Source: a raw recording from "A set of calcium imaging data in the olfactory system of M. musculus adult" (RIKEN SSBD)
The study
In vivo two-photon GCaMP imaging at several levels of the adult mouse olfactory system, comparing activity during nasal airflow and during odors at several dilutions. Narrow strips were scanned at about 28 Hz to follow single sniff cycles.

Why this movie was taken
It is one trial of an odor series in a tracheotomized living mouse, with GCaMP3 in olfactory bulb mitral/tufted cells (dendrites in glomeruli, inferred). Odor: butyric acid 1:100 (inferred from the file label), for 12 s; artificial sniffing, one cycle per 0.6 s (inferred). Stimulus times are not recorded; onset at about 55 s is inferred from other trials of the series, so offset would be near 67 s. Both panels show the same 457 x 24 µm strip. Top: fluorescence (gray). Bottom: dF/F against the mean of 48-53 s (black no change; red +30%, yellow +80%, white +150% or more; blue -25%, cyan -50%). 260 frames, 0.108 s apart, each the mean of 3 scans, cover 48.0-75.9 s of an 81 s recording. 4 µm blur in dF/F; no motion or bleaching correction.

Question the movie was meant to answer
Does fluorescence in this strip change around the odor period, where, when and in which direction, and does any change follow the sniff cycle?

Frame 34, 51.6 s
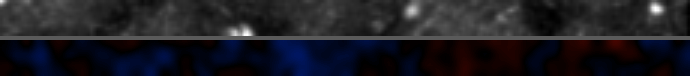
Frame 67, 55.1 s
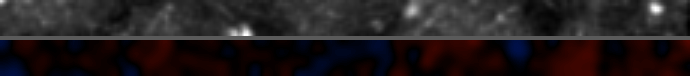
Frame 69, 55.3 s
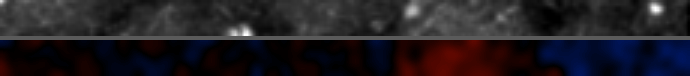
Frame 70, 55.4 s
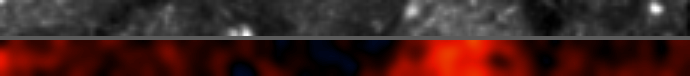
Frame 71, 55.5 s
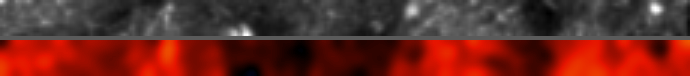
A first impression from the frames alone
Odor advances one glomerulus in the sniff cycle, and the advance outlasts the odor while its neighbour keeps its old timing. Seen (earlier measurements): with airflow alone the two regions peak nearly together. During the odor the first tuft peaks about 0.13 s earlier while tissue beyond the gap barely moves. At 69-72 s the first tuft is still about 0.1 s early, although the neighbour is back to its pre-odor pulse size and phase. The advance is similar for small late-odor swings (about 20%) and large post-odor swings (about 40%). Inference: the similarity weakens the simple idea that a larger volley peaks earlier because of its size. It suggests a change in which input or cell type (for example tufted rather than mitral dendrites) dominates, or a lower firing threshold. A phase shift outlasting the stimulus would be a short memory in a timing code.

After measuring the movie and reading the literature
Odor-shifted sniff timing persists after odor ends
In four of four trials on one imaged strip of one mouse's smell center, a patch of output-cell dendrites peaked about a tenth of a second earlier in each artificial sniff once butyric acid arrived, and was still early about 7 seconds after its neighbour had regained its old rhythm, but the patch was still strongly active and may still have been driven by leftover odor.

Neighbouring glomeruli in this tracheotomized mouse follow the same artificial sniff, each at its own time. Before odor, the first tuft has a weak rhythm leading the tissue beyond the dark gap by 33-68 ms. With butyric acid it peaks about 100 ms earlier relative to that neighbour, and stays about 99±18 ms early after odor, in 4 of 4 trials of this one tuft. It is still early at 72.6-75.9 s. Troughs move with peaks, so the whole response starts earlier. The neighbour advances slightly in odor, then returns to its old phase.

The tests that would decide the cause cannot be run here: there is no odor or airflow record, other dilution, air-only trial or recording of receptor axons, and the movie ends at 75.9 s. What can be tested holds with one weakness. Frame averaging, sampling, display scaling, motion and the sniff clock do not explain it. But subtracting the whole gap signal as haze reduces the post-odor shift to 28-93 ms, weakest in trial 20, and makes post-odor timing 23-51 ms later than late-odor timing. So the sign is secure; the size, and the equality of the two advances, are not.

The interpretation is only partly supported. Pulse size alone does not set timing: post-odor pulses are 2.1-2.6 times larger than late-odor ones but no earlier in absolute lag, and the neighbour at similar amplitudes stays late; a saturating curve for the tuft alone remains possible. Yet 'outlasting the odor' does not show memory. Near 70 s the tuft is at 1.6-1.9 times baseline, with pulses 4-6 times pre-odor size, having risen as the neighbour fell. This is a strong post-odor response. Rebound and long-lasting post-odor activity are reported in mitral/tufted glomeruli, as is incomplete odor clearance. I favour residual odor drive or release from inhibition (about 65%, inferred). Against that, the phase does not drift back while the response declines, the best evidence for a state change (about 20%). A tufted takeover is not favoured: putative mitral cells are the ones reported to advance.

Of papers opened, PMC7378796 is nearest for the odor advance and PMC13066794 for post-odor activity. The likely source paper could not be opened and probably covers the in-odor advance. What may be new is the advanced phase held through a post-odor response while one neighbour resets.

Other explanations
1. A state change without odor (other dominant cell type, lasting lower threshold): about 20%. For: stable post-odor phase in 4/4 trials, little affected by amplitude. Against: residual odor untested; and in a patch-clamp study putative mitral, not tufted, cells advance in odor, so 'tufted takes over' is not favoured.

2. A bigger volley simply peaks earlier: about 8%. Against: post-odor pulses are 2.1-2.6 times larger than late-odor pulses yet no earlier in absolute lag (4/4), and N at 10-17% amplitude sits about 150 ms later. Not excluded: a curve that saturates above pre-odor size, because T's pre-odor and odor amplitudes do not overlap.

3. The pre-odor T rhythm is stray N-phase light hiding an already early T: about 5% as the whole cause. It would need 1.56-2.76 display units of haze; the gap has 0.87-1.05. As a partial cause it is live: full gap subtraction cuts the post-odor shift to 28-93 ms, most in trial 20. Spread between regions is limited: post-odor T is about 5 times N in raw units, yet the near edge of N leads its far part by 8-15 ms after odor against 2-13 ms before.

4. Motion, aliasing, clock drift, indicator kinetics or display processing: about 2%.

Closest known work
Nearest opened, for the in-odor advance: PMC7378796 (passages read). Same: odor advances sniff-locked firing of putative mitral cells (268.6 to 206.7 ms after inhalation, graded with evoked rate), while putative tufted cells barely move. Differs: spikes in single cells; the passages read give no post-odor timing.

Nearest opened, for the post-odor part: PMC13066794 (passages read). Same: post-odor responses in mouse mitral/tufted glomeruli, anticorrelated with odor responses, including rebound after suppression and lasting many seconds. Differs: the passages read concern response amplitude, not sniff phase.

PMC6597857 (passages read). Same: artificial inhalation with two-photon imaging, and a caution that small post-odor transients likely reflect incomplete odor clearance. Differs: 0.25 Hz, single-inhalation dynamics.

PMC4672005 (passages read). Same: response latency and its dependence on concentration and adaptation. Differs: no post-odor phase seen in the passages read.

Iwata et al. 2017: not available here, not opened. Patterson et al. 2013 'odor afterimage': seen only as a citation, not opened.

Left as new, as far as I read: the odor-advanced phase kept through the post-odor response while a neighbour resets, in one tuft.

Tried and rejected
Rejected:
- Stray light as the whole cause. Not rejected as a partial cause: post-odor shift -28 to -93 ms after full gap subtraction.
- Brain motion at the sniff rate: 0.01-0.08 display units against 2-13 measured. The jump at 74.6 s was excluded in a check.
- Averaging and sampling: each frame is a mean of 3 scans, 0.108 s apart. It blurs both regions equally and cannot shift one against the other; 0 and -100 ms shifts injected on the 0.108 s grid came back with a spread of 3-6 ms. The injection did not simulate the 3-scan mean itself.
- Display projection, gamma and clipping: no effect on phase.
- Excerpting: the movie stops at 75.9 s of 81 s, so persistence is shown only to there.
- Sniff-generator shift: N returns to its old phase to within about 16 ms.
- Peak-only distortion: the trough moves too.

Not settled:
- One saturating phase-amplitude curve for T alone.
- Columns 280-350 lose their airflow rhythm in odor and have only partly recovered it afterwards, so N's quick recovery is not shared by every neighbour; columns 10-185 shift by about 190 ms in odor but are too weak afterwards to time.
- The first motion script failed and was replaced by a check.

